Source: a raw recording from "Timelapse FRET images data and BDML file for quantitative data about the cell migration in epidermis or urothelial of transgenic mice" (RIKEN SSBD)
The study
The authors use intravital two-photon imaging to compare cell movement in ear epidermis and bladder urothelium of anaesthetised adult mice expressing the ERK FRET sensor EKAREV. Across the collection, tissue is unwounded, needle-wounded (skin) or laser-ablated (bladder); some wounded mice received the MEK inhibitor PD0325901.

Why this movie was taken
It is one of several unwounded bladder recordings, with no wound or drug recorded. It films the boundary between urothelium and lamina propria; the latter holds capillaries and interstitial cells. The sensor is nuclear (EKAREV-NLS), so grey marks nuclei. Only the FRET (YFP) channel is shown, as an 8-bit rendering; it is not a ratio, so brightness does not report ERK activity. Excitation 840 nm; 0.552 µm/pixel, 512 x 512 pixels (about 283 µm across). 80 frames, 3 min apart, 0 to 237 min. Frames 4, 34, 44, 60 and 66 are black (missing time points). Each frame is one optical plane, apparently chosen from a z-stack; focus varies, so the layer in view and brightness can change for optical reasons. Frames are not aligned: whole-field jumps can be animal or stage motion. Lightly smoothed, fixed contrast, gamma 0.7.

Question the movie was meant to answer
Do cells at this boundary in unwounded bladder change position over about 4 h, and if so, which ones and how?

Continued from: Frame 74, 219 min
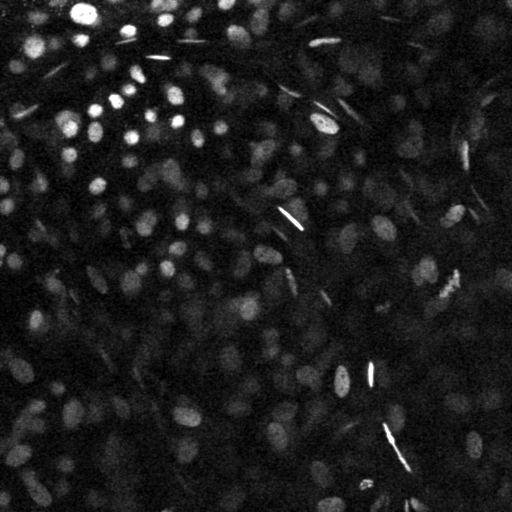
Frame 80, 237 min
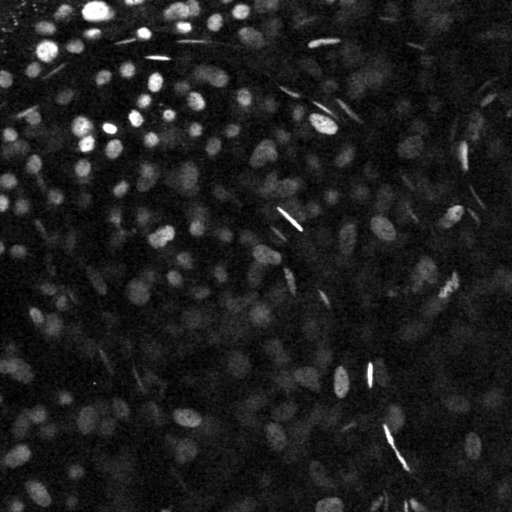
The epithelium ends the recording still sliding over an anchored stroma, now a little more slowly. Compact and medium nuclei advance about 6–13 µm in 18 min (typically 9–10 µm) without reversal, and the pace relative to the slivers eases from about 0.57 to 0.5 µm/min in the last 9 min. Slivers and sharp stromal ovals stay within about 1–2 µm. Summing intervals gives roughly 130 µm in 4 h. Still stroma does not by itself favour crawling, because a mucosa pulled or unfolding over an immobilised wall could also slip.

A compact nucleus that overlapped a broader one pulls about 5 µm clear of it, again indicating slip between layers or local strain. A neighbour narrows steadily into a bright bar about 8 by 5 µm, perhaps through tilting, squeezing or early condensation; a nuclear sensor would normally disperse at mitosis, which argues against a metaphase plate.

In the stroma, a ragged nucleus shifts about 15 µm in 3 min, rounds up, stretches to about 20 µm, shortens and fades. Another straightens to about 16 µm and recurls into a loop while holding within about 5 µm as epithelial nuclei drift past, so the sheet does not carry it. Looped, lobed and highly pliable nuclei fit mouse granulocytes [PMC1310526], though a leukocyte marker is missing.

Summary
The urothelium is a stratified epithelium attached through a basement membrane to the lamina propria, which carries capillaries and interstitial cells. In this unwounded bladder the epithelium slid over that layer for the whole recording. By 12 min compact, medium and large nuclei were moving together away from the granule-rich side, while sliver-shaped and some oval nuclei, probably endothelium or fibroblasts, stayed put. Measured against those fixed nuclei, the drift was remarkably steady: about 0.45 µm/min at first, 0.5–0.6 µm/min for most of the movie and about 0.5 at the end, without reversal, totalling roughly 130 µm summed over successive cells. Apparent pauses and spurts were mostly jolts of the whole tissue.

Neighbours were mostly kept, but the sheet deformed: cells near the middle slivers bent aside, spacings opened or closed, and over 4 h the heading of much of the sheet turned by about 15–20°. As the plane came to lie more in the stroma, more fixed nuclei appeared beneath the sheet. From about 126–135 min, ragged, shape-changing nuclei moved independently in the stroma. Collective crawling and passive slip of the mucosa both remain possible; persistence and a still stroma do not decide between them.

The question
Yes. Cells at this boundary change position, and they are mainly the epithelial cells, moving as a connected, deforming sheet. Most slivers and sharp stromal ovals held within about 1–2 µm between notes. The 0 and 51 min frames show round nuclei advancing past the paired slivers; 96, 144 and 237 min show further fixed slivers and ovals keeping their places while the epithelial nuclei around them change. A second kind of mover is a few interstitial cells, probably leukocytes, covering up to about 20 µm in 3 min and turning back.

The movie answers "which cells" and "do they move" clearly, "how" not: single planes with varying focus hide layer identity and attachment. Nor does it show that sliding is usual. In two other unwounded bladder recordings from the collection no comparable shear was found; in one of them, epithelial nuclei shifted less than about 10 µm past the slivers in 4 h.

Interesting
1. Slip exceeds many cell diameters. Basal cells may be remaking adhesions and crawling, or the epithelium may have loosened from its matrix through handling, filling or an unseen injury. In an earlier protocol for imaging such mice, the wall was held by suction and the bladder distended [PMC5112504]; this movie's mounting is not recorded. The slip is near certain; its cause is not. Test by labelling basement membrane and basal protrusions, fixing bladder volume by catheter, and comparing the ERK ratio and speed with and without PD0325901.

2. The sheet strains unevenly. Neighbours differed by several micrometres in travel and regions took different headings, which could mean slip between layers, or drag or guidance from anchored tissue. I am moderately sure, because depth overlap misleads. Test with full z-stack tracking, a membrane label and layer markers such as keratin 5 and uroplakin.

3. Ragged stromal nuclei stretch to about 20 µm, round up into loops or lobes, and move at 2–6 µm/min (from 126–135 min, clearly at 135–171 and 213–237 min). That they are motile leukocytes is likely; lobulated or ring-shaped nuclei are typical of mouse granulocytes [PMC1310526], but the cell type is a guess. Whether they are normal patrols or drawn by surgery is unknown. Test with a neutrophil reporter, vascular dextran and faster imaging.

